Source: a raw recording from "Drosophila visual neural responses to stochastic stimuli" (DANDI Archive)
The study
The authors altered ion channel expression in single cell types of the fruit fly motion-detection circuit, to ask how the timing of excitatory and inhibitory inputs relates to the speed tuning of the direction-selective T4 (light edges) and T5 (dark edges) cells. Mi1 is one of the excitatory inputs to T4.

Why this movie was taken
It is one of many recordings comparing manipulated flies with genetic controls, and was not chosen for what it shows. A living female fly, with the potassium channel slowpoke overexpressed in Mi1, was imaged by two-photon microscopy in the optic lobe. T4 and T5 carry GCaMP6f (brighter when calcium rises); Mi1 itself is not the imaged cell. Left: fluorescence, fixed contrast. Right: dF/F against each pixel's 25th percentile, black -30.7%, white +186.3%. The clip is the first 59.69 s of a longer session: 195 frames, 4 raw frames averaged in each, about 0.31 s apart if the stated 13 Hz is right (a series header says 3 Hz). Visual stimuli were used, but what was shown when is not stored. Scale and orientation unknown. Stored frames appear motion-corrected, so black margins and jumps can be artefacts; 3 raw frames were moved back. Horizontal stripes or uniform flicker are probably stray stimulus light. Bleaching is uncorrected.

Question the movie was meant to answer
When and where does calcium change in T4 and T5 cells during the visual-stimulus session in a fly with altered Mi1?

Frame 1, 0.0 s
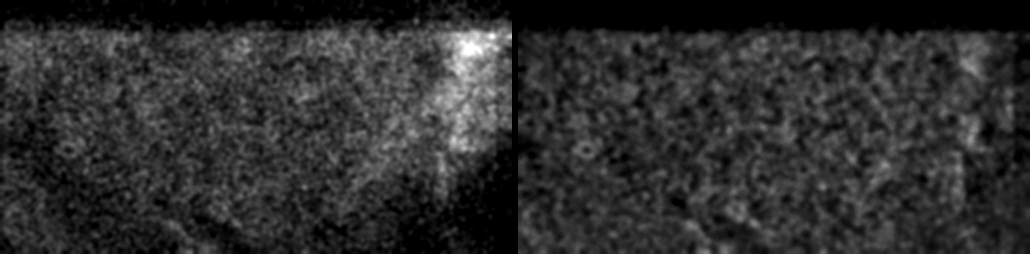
T4 and T5 are the fly's first direction-selective neurons, and at this moment their calcium is close to resting level. From other work, each T4 dendrite in the medulla combines spatially offset inputs: fast excitation from Mi1 and Tm3, with slower or inhibitory signals on its flanks. Motion in the preferred direction makes these inputs cooperate, so T4 depolarises and calcium enters. T5 does the same for dark edges in the lobula using other inputs, mainly Tm cells, and both types send axons to four directional layers of the lobula plate.

Here Mi1 carries extra Slowpoke, a calcium-activated potassium channel that probably repolarises it sooner or weakens its output. GCaMP6f in T4 and T5 reports the downstream effect, which should fall more directly on T4 because Mi1 does not drive T5 dendrites directly.

The brightest tissue, along one edge, is probably dense T4/T5 neurites, though it could simply hold more indicator. A small ring in the dimmer expanse may be a cell body with a GCaMP-poor nucleus. Most dF/F is fine speckle near baseline, and the slightly raised patches beside the bright tissue and around a few small structures cannot be called responses from one frame.

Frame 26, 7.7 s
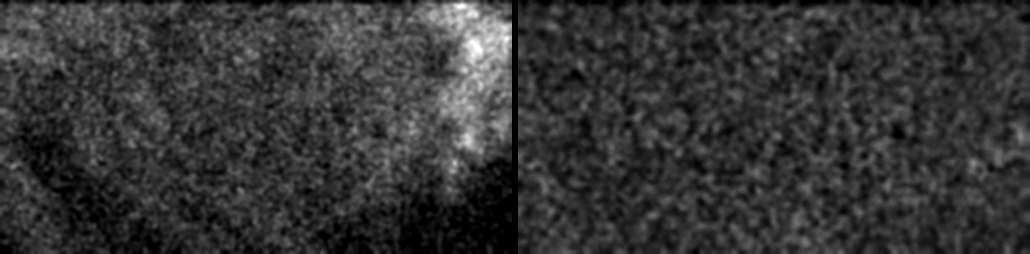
T4 and T5 show one weak, diffuse calcium rise as the recording starts, then stay near baseline. The GCaMP6f signal in the dim tissue climbs within 0.6 s to roughly 15% above its later resting level and is mostly back by 1.2 s. The empty area outside the tissue does not brighten, so stray light is an unlikely cause. Other flies in this study also brighten within the first second, which suggests a shared event such as the display or the laser scan switching on, though instrument settling is possible.

The raised patches, the ring and the small structures in the first frame are better read as tissue displacement, because they fade as the tissue settles into place. After that no patch of neurites grows and persists. The dense tissue along the edge stays bright while its dF/F stays low, so its brightness probably reflects many indicator-filled neurites or steady resting calcium rather than new activity. Faint flecks along it fit residual movement.

This quiet cannot be credited to extra Slowpoke in Mi1, because an absent or ineffective stimulus would look the same.

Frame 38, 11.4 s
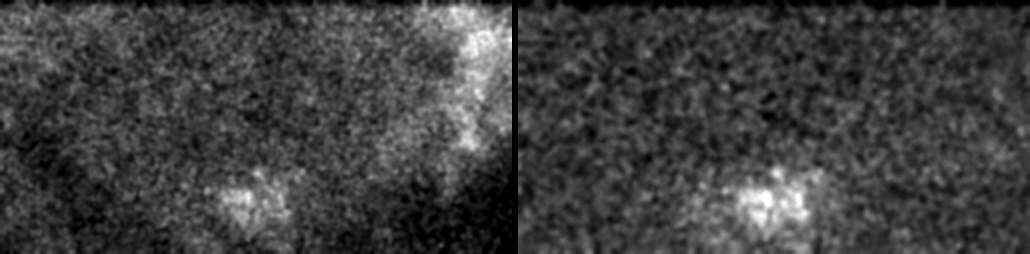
A compact group of T4 or T5 neurites now fires the first strong, localised calcium response of the clip. Only a faint haze precedes it at 11.1 s; by 11.4 s the GCaMP6f signal reaches dF/F near the top of the display. Such a fast rise fits calcium entering through voltage-gated channels as the cells depolarise. Tissue movement is an unlikely cause, because the dense bright border keeps its shape, place and low dF/F.

The response is confined to one patch near the margin of the dim tissue, with several brighter spots inside and a weaker surround. Five other flies in this study, two of them controls, also begin to respond within about a second of this time, so a shared visual stimulus is far more likely than spontaneous firing. In other work, each optic-lobe neuropil is arranged retinotopically (PMC5582866), so a stimulus crossing a small part of the visual field would activate such a cluster.

The dim tissue therefore contains responsive neurites despite its low resting fluorescence. If these are T4, extra Slowpoke in Mi1 has not silenced them; if T5, the response says little about Mi1.

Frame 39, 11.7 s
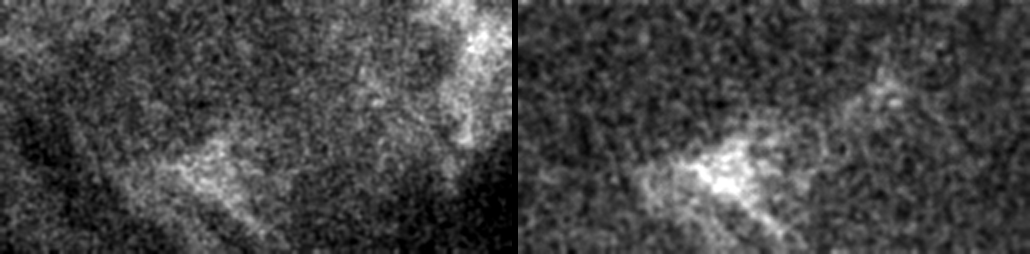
The T4 or T5 response is passing from one set of neurites to another rather than simply fading. Within about 0.3 s, much of the first cluster's far side drops toward baseline dF/F, while neurites deeper in the dim tissue reach the top of the display. The dense border holds its place, so wholesale tissue movement is unlikely, though a small focal shift could contribute.

The active neurites now resolve into a branching shape: a compact core, probably packed arbors or terminals, with a thin strand running back to the tissue margin. Calcium along that strand suggests it belongs to the same active cells, perhaps their axons. A weaker second patch also appears toward the dense border, so a separate group is now active.

Neighbours activated in turn would fit a stimulus moving across a retinotopic map, as known from other work, with calcium cleared quickly behind it. Without stimulus timing this remains a guess, and T4 and T5 still cannot be told apart.

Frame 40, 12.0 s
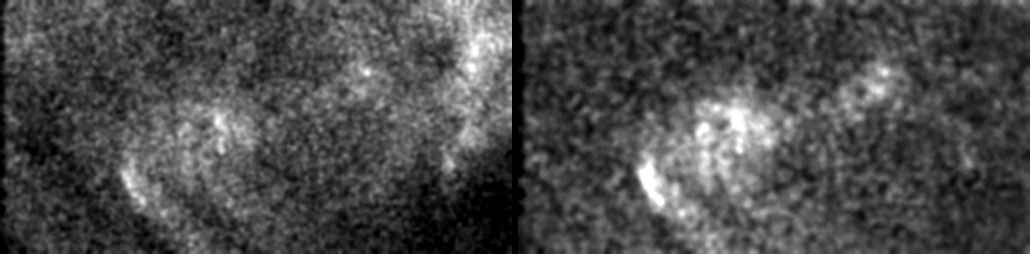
T4 or T5 activity is moving on through the tissue: neurites ahead of the old core switch on while those behind it fall silent. The core breaks into separate spots, most of them deeper than before, and the strand that ran from it falls toward baseline. A narrow strip along the tissue margin, only weakly raised 0.3 s ago, now reaches the top of the dF/F display, and the patch toward the dense border brightens further. Strip, core and patch form a broken arc that has advanced away from the starting point as a whole.

The strip may be a bundle of axons or part of a thin synaptic layer. In other work, T4 and T5 terminals in different lobula plate layers prefer different directions (PMC5582866), but nothing here identifies the layers.

Sites that were active 0.3 s ago have lost between a third and two thirds of their signal, which GCaMP6f can do as calcium is cleared. The dense border has moved hardly at all, so focus need not be involved. Orderly activation across a retinotopic map, as by a moving edge, fits better than random redistribution.

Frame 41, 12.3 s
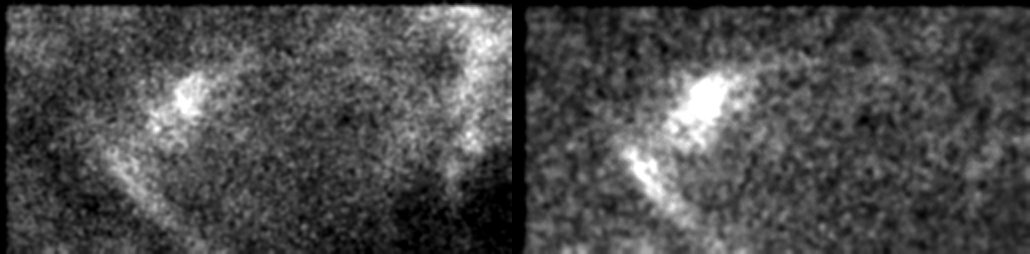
The band of active T4 or T5 neurites continues to advance, and its leading part is a compact core whose GCaMP6f signal saturates dF/F. The core now lies deeper in the dim tissue, farther from where the response began, with a weaker speckled fringe facing the marginal strip. The strip stays active and has moved the same way along the margin, away from the dense border. A faint strand leaves the core toward that border, perhaps a connecting neurite, while the second patch on that side falls to baseline.

The dense border shifts by less than a hundredth of the field's width, far less than the core's advance, and it moves as one piece. The core is therefore mostly a new set of neurites gaining calcium, while the set active 0.3 s ago is losing it. Switching on ahead and off behind is what a moving edge should do as it crosses a retinotopic map. The small shift could blur the edges of these structures but does not explain them.

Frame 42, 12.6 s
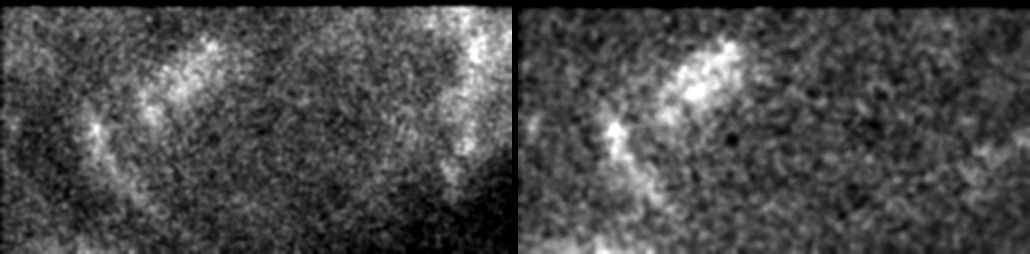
T4 or T5 activity moves farther from its starting point, spreading over new neurites as it dims in the ones it leaves. The solid core of 0.3 s ago becomes a longer group of separate spots whose leading end lies deeper again, with only a few still at the top of the dF/F display. The spots may be individual terminals or arbor branches. The marginal strip also advances along the margin, brightest at its leading end and fading behind.

A new bright patch appears at the nearby field edge, beyond the tissue margin. The whole brain shifts slightly in this frame, by about a hundredth of the field's width, too little to carry such a patch into view. It is more likely another group of T4 or T5 neurites joining the response. The dense border moves as one piece, so there is no sign of tilt.

Any one site stays bright for well under a second, although the episode as a whole has lasted more than a second. That is the signature of activity travelling through a population.

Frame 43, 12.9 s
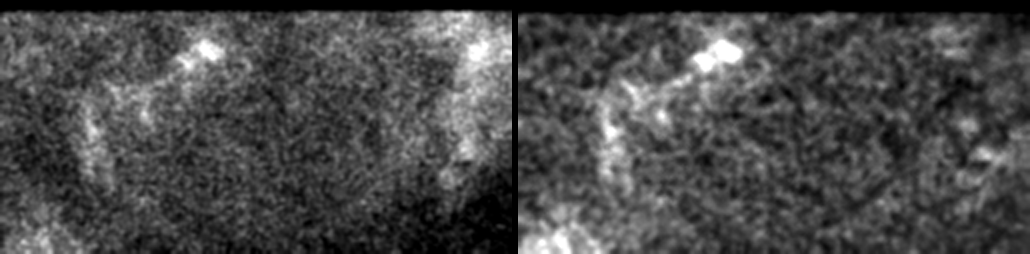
The leading end of the travelling T4 or T5 response reaches the far side of the dim tissue, where two compact swellings saturate dF/F. A thin process runs back from them toward the margin and meets short branches and an isolated spot. Swellings on a fine neurite suggest large varicosities or terminals, though small cell bodies are possible. Their place in the sequence, just ahead of the last core, fits calcium entering the next cells along the map.

The fly's brain also jolts here, more than in any earlier frame of this episode. The dense border shifts by about a twentieth of the field's depth but keeps its form, so the movement is mainly sideways and not a change of depth. It probably explains the small ring of raised dF/F at the end of the border, and it exaggerates the apparent shift of the swellings and the tilt of the strip.

The patch at the nearby field edge grows and outlasts the jolt's direction of travel, so it is more likely rising calcium. The jolt adds to the picture but does not create the response, which was already advancing in steadier frames.

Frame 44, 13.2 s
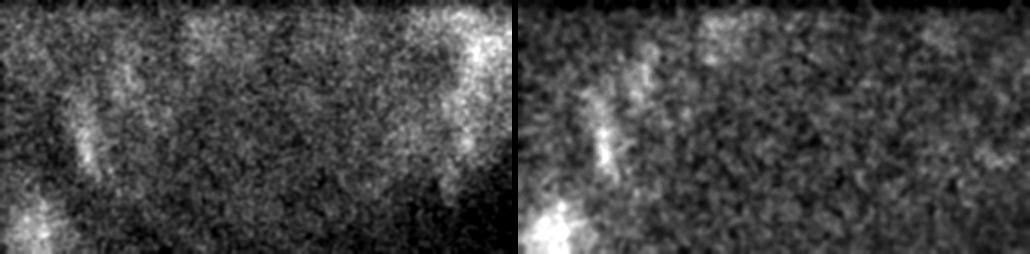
Calcium is falling in the two T4 or T5 swellings as the response passes beyond them, while other neurites are still being recruited. The swellings' site keeps about a third of its dF/F after 0.3 s, and a faint diffuse patch remains still farther along, at the far edge of the field. Fast GCaMP6f decay could produce much of that fall, and the brain sliding part of the way back adds to it. The process that ran from them to the margin fades too.

The marginal strip becomes a narrower, sharper line and keeps gaining signal, and the patch at the nearby field edge becomes compact and saturates. The dense border loses its ring as the tissue slides back, but these two sites brighten in the same frame. Movement toward the resting position cannot easily explain structures that grow brighter.

The active neurites are therefore probably two or more groups with different timing: the deep ones are ending their response while those at the margin and beyond it approach their peak. They could lie in different layers, but the frame does not identify them.

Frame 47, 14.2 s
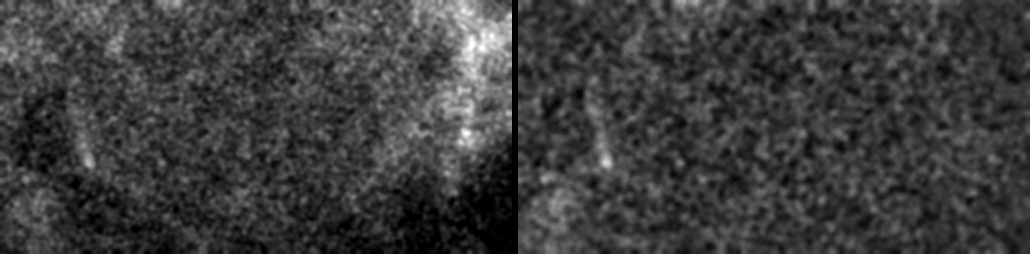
The last T4 or T5 neurites of the response pass their calcium peak and recover. The marginal strip broadens and saturates dF/F at 13.5 s, 0.3 s after the patch at the nearby field edge peaked. The patch is already breaking into spots by then. Both fall smoothly afterwards, and by 14.2 s the patch is a faint haze and the strip a thin, dim line with one brighter spot at its deep end.

The strip's deep end stays in place throughout. Its signal builds over about a second and loses nearly half over the next 0.6 s, as GCaMP6f should when calcium enters and is then cleared. The dense border is back within about a hundredth of its usual position, so movement has little part in this decline. The surviving spot could be a varicosity clearing more slowly, or one that simply holds more indicator.

The order of events, from the deep core to the edge patch and then the strip's peak, shows that the activity visited different neurites in turn and did not end everywhere together.

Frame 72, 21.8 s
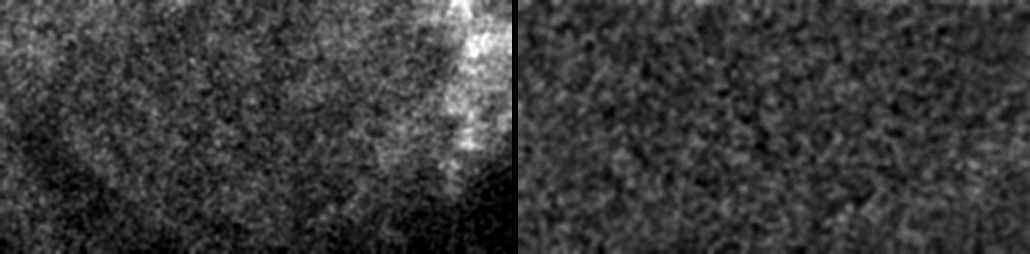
T4 and T5 return to near-resting signal, apart from one brief flare at 16.0 s. The marginal strip is gone by 14.8 s and the patch at the nearby field edge is very faint by then, their calcium presumably cleared. At 16.0 s the same patch and a small spot at the deep end of the strip brighten together, the patch to more than half its earlier strength, and both are gone by 16.3 s. The brain shifts slightly just before and after, so a twitch may contribute. A short second discharge of the same cells would look the same.

A faint raised band along the tissue margin at 17.8 s and flecks on the dense border come and go with small movements. The dark gap beside the margin was also there before the response, so it need not mean a changed focal plane; resting neurites there are simply dim.

A slight uniform lift of signal persists, and it extends outside the tissue, as stray light from a brighter screen would. If so, the edge that crossed was probably light, and T4 would be the main responders. That remains a guess.

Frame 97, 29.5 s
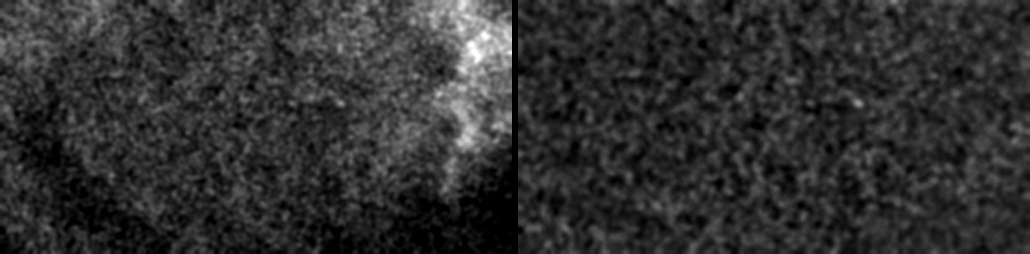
A second, weaker wave of T4 or T5 activity crosses the tissue between 23.4 and 24.9 s. It begins as a thin band of raised GCaMP6f signal along the tissue margin, which by 23.7 s runs from the nearby field edge toward the dense border. At 24.0 s two compact patches lead it, at roughly half the strength of the first wave. They move away from the margin at 24.3 and 24.6 s, reach the far field edge by 24.9 s and are gone by 25.2 s.

The dense border hardly moves during this time, so neither sideways movement nor tilt explains a signal that advances steadily. Neighbouring cells depolarising in turn, as a stimulus crosses their part of the visual field, would do so. Several other flies in this study respond near the same time, which makes a shared stimulus likely.

The whole field then darkens, including the area outside the tissue, as if the screen dimmed. A dark edge would do that and would drive mainly T5, which Mi1 does not contact directly; this is a guess. After 25.2 s the cells are quiet, and flecks on the dense border fit small movements.

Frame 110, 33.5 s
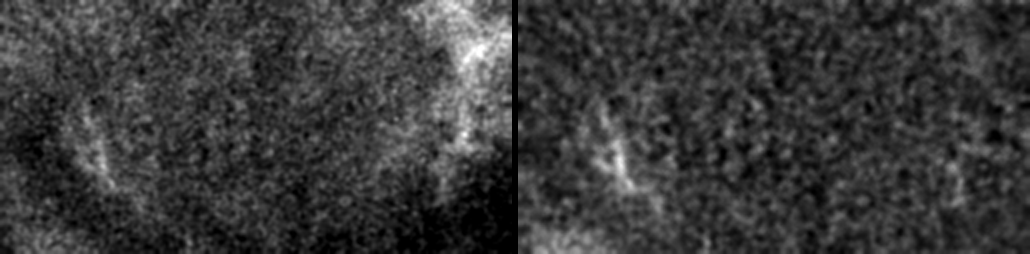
A strong wave of T4 or T5 activity begins again, this time on the far side of the dim tissue and travelling toward the margin. dF/F is fine speckle at 32.3 s. By 32.9 s a compact spot far from the margin brightens strongly, perhaps a terminal or a cluster of them. At 33.2 s it has faded and weaker spots lie between it and the margin; at 33.5 s a thin, forked process is bright near the margin itself, with a hazy patch at the nearby field edge.

The direction is opposite to that of the waves near 12 and 24 s, as expected if a stimulus crosses the same part of the visual field the other way. Other flies in this study also respond between about 32 and 35 s, so this is probably visual drive.

The brain does shift a little, and that probably accounts for the raised dF/F at the lower tip of the dense border. The shift is only about a hundredth or two of the field's width and the border keeps its form, so it cannot carry the active site across a large part of the tissue.

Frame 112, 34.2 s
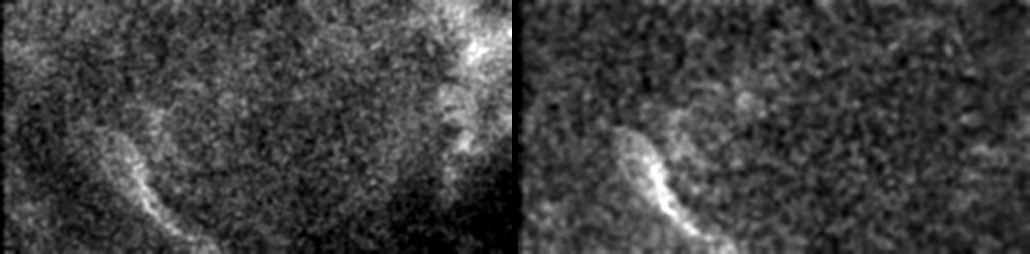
The T4 or T5 response has reached the tissue margin and now runs along it. The fork of 33.5 s gives way to a beaded strip at 33.8 s and by 34.2 s to a long band that saturates dF/F and extends to the field edge. A fainter sheet flanks its outer side, as expected if a thin synaptic layer or axon bundle is cut obliquely. The fork may have been the first active part of this band.

Calcium entry into successive neurites is the best explanation. The dense border does not shift appreciably between 33.8 and 34.2 s, yet the band lengthens toward that border and its centre advances in that direction. The site at its middle more than triples its dF/F in one frame. The hazy patch at the field edge meanwhile fades, as neurites at the start of the path recover.

Faint patches also appear deeper in the dim tissue, between the band and the dense border, so a deeper group is starting to respond. A strip along the margin took part in the first wave as well, but there it moved away from the border; here it moves toward it.

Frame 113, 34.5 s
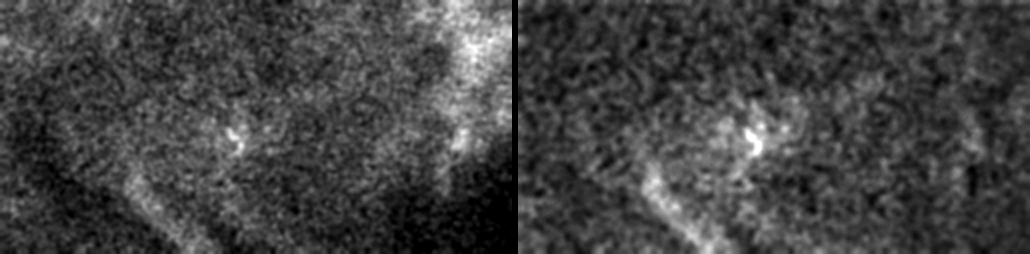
The wave of T4 or T5 activity moves deeper toward the dense border, and a small, curved structure there now saturates dF/F. The curved shape, with an isolated spot and a faint halo around it, would suit a terminal or a bend in a neurite with fine branches nearby. It was near baseline at 34.2 s, so calcium has risen within 0.3 s as these cells depolarised, which GCaMP6f is fast enough to report.

The marginal band is broader and dimmer and has faded most at the end it started from, as cells that fired earlier clear their calcium. The tissue shifts slightly, which probably gives the raised dF/F beside a dark patch at the dense border's lower tip, but the border keeps its form and the shift is about a hundredth of the field's width.

The first wave also recruited a deep core and a marginal strip, and its pattern 12.0 s into the clip resembles this one closely. The same neurites therefore seem to respond in both waves. Because the waves travel in opposite directions while these cells answer both, the plane probably holds several T4 or T5 subtypes, though this is a guess.

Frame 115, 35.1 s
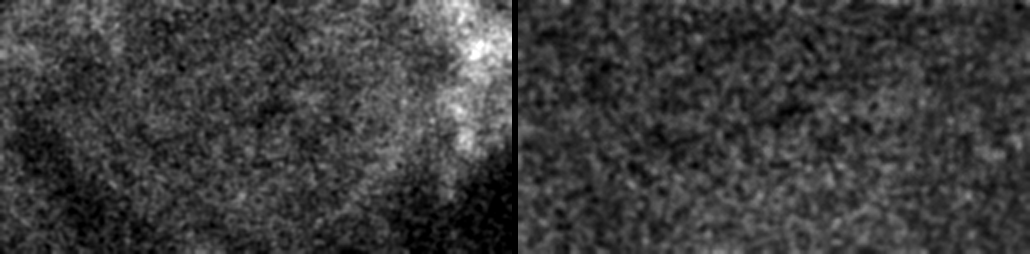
The T4 or T5 response is ending, and the deep structure shuts off abruptly. By 34.8 s it thickens in place into a compact, saturated body, perhaps a terminal, while the marginal band breaks down to faint patches. At 35.1 s both are gone. A faint, broad haze is left in the dim tissue closer to the dense border, in the direction the wave was travelling.

The loss is steep: about seven-eighths of the dF/F at that site disappears in one 0.3 s frame, faster than most of the decays seen so far, in which roughly half the signal survives a frame. A slight shift of the brain may have carried so small a structure partly out of the plane. However, another fly of this genotype and a control also lose bright structures sharply within about half a second of this time, so the shared stimulus ending its drive probably matters as well.

The dense border moves only about a hundredth of the field's width and keeps its form throughout, so a large change of depth is not needed to explain the episode. The response as a whole fits activity swept from the far side to the margin and on toward the border.

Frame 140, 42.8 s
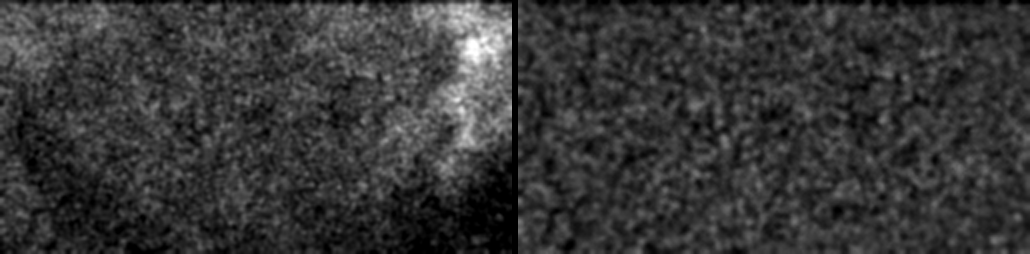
T4 and T5 finish the wave and return to near-resting calcium. At 35.4 s a faint oblique band appears along the lower tissue edge nearest the dense border, the last and farthest site in the wave's path, and it is gone by 35.7 s. No patch of neurites then rises and persists up to 42.8 s.

The fluorescence stays slightly raised everywhere, including outside the tissue, as it did after the first wave. Stray light from a brighter screen would do that, and similar slow lifts occur at these times in the other flies. If a light edge has just crossed, T4 would have been the main responders, though the frames cannot prove it.

A faint raised line along the tissue margin near the dense border's lower end at 41.5 s is gone by 42.8 s. It follows the tissue edge and is weak, so slight movement explains it better than depolarising neurites.

Long quiet between brief waves is what T4 and T5 should show when nothing moves on the screen. The quiet itself says nothing specific about Slowpoke in Mi1.

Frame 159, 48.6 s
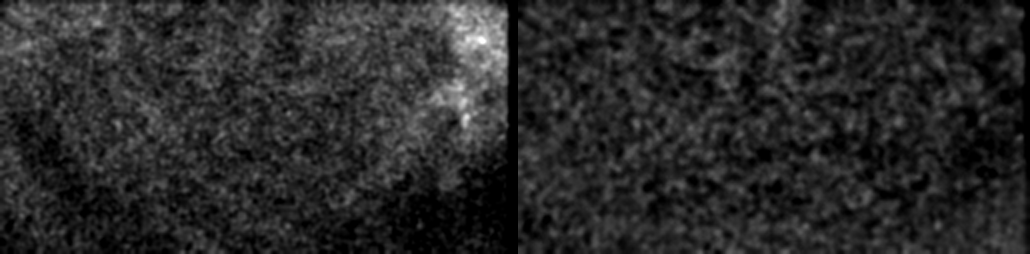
The T4 or T5 neurites respond twice more, and visual drive explains this better than movement. From 44.0 to 44.6 s a short pair of parallel strands brightens along the tissue margin, perhaps two neurites or the two faces of a thin layer. As it fades, weak patches appear at the far field edge from 45.2 to 45.8 s. A new wave then travels back toward the margin: at 46.5 s a thin marginal band and a compact deep spot, perhaps a terminal, light up, and both advance at 46.8 s. The spot then fades while the band advances again at 47.1 s, and it is gone by 47.4 s.

The dense border stays within about a hundredth of the field's width while these signals rise, so movement is not their main cause. The other flies also respond between about 45 and 48 s. The field then darkens even outside the tissue, so a dark edge and mainly T5 cells are plausible, as a guess.

By 48.6 s the border itself has narrowed and dimmed and the brain has shifted, with a dark registration margin. This is movement without a clear calcium rise, and it shows that displacement alone does not make these bands and spots appear.

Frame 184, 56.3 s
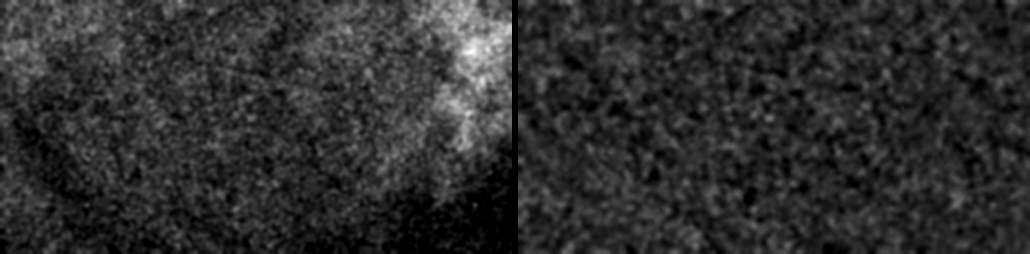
T4 and T5 remain close to resting calcium for these eight seconds, with two weak, brief candidate signals and no wave of activity. At 51.1 s a short, elongated structure on the side of the dim tissue away from the dense border shows moderately raised dF/F. It could be a neurite segment or a small cell body. By 52.3 s only a faint trace remains, at the nearby field edge, so the structure has more likely moved with the tissue than gained and cleared calcium.

At 53.8 s a faint oblique band of neurites, roughly parallel to the dark gap, rises slightly and is almost gone by 55.1 s. A small local depolarisation would look like this, but so would a grazing section through the layer as the tissue moves.

The brain is in fact less steady here than during the earlier responses. The dense border is shifted or changed in form at 48.6, 50.5 and again near 53.8 s, and its signal averages about a tenth lower than before, which suggests a modest change of depth. Strong displacement with so little dF/F further separates movement from the earlier travelling responses. None of this can be linked to Slowpoke in Mi1.

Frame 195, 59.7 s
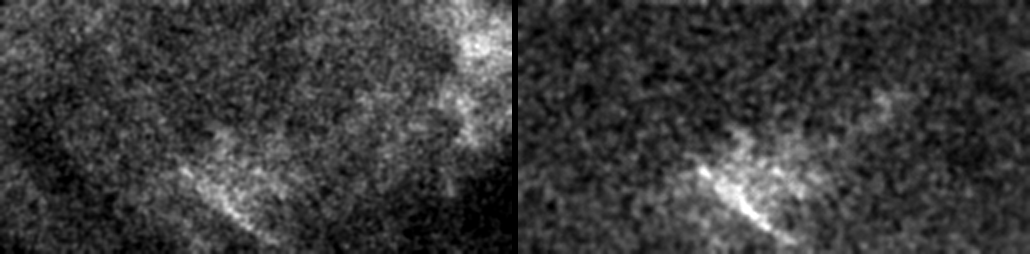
A new strong wave of T4 or T5 activity begins as the clip ends, and it repeats the opening of the first one. dF/F is still fine speckle at 59.1 s. At 59.4 s a compact patch lights up near the tissue margin; by 59.7 s a thin, straight strand saturates the display, with a patchy cloud on its deeper side and a small separate patch toward the dense border. The strand could be an axon bundle or the edge of a synaptic layer, and the cloud its branches or terminals.

Patch, then strand, cloud and second patch appeared in the same places and the same order at 11.4 and 11.7 s, 48.0 s earlier. The same cells are therefore probably answering the same stimulus again. The dense border holds its place in both frames, so cells depolarising together is the best explanation and movement adds little.

The clip stops before any decay. Signal also rises near this time in the other flies, controls included, so T4 or T5 cells still respond with extra Slowpoke in Mi1. Whether they respond later, longer or to other speeds cannot be told without the stimulus record.

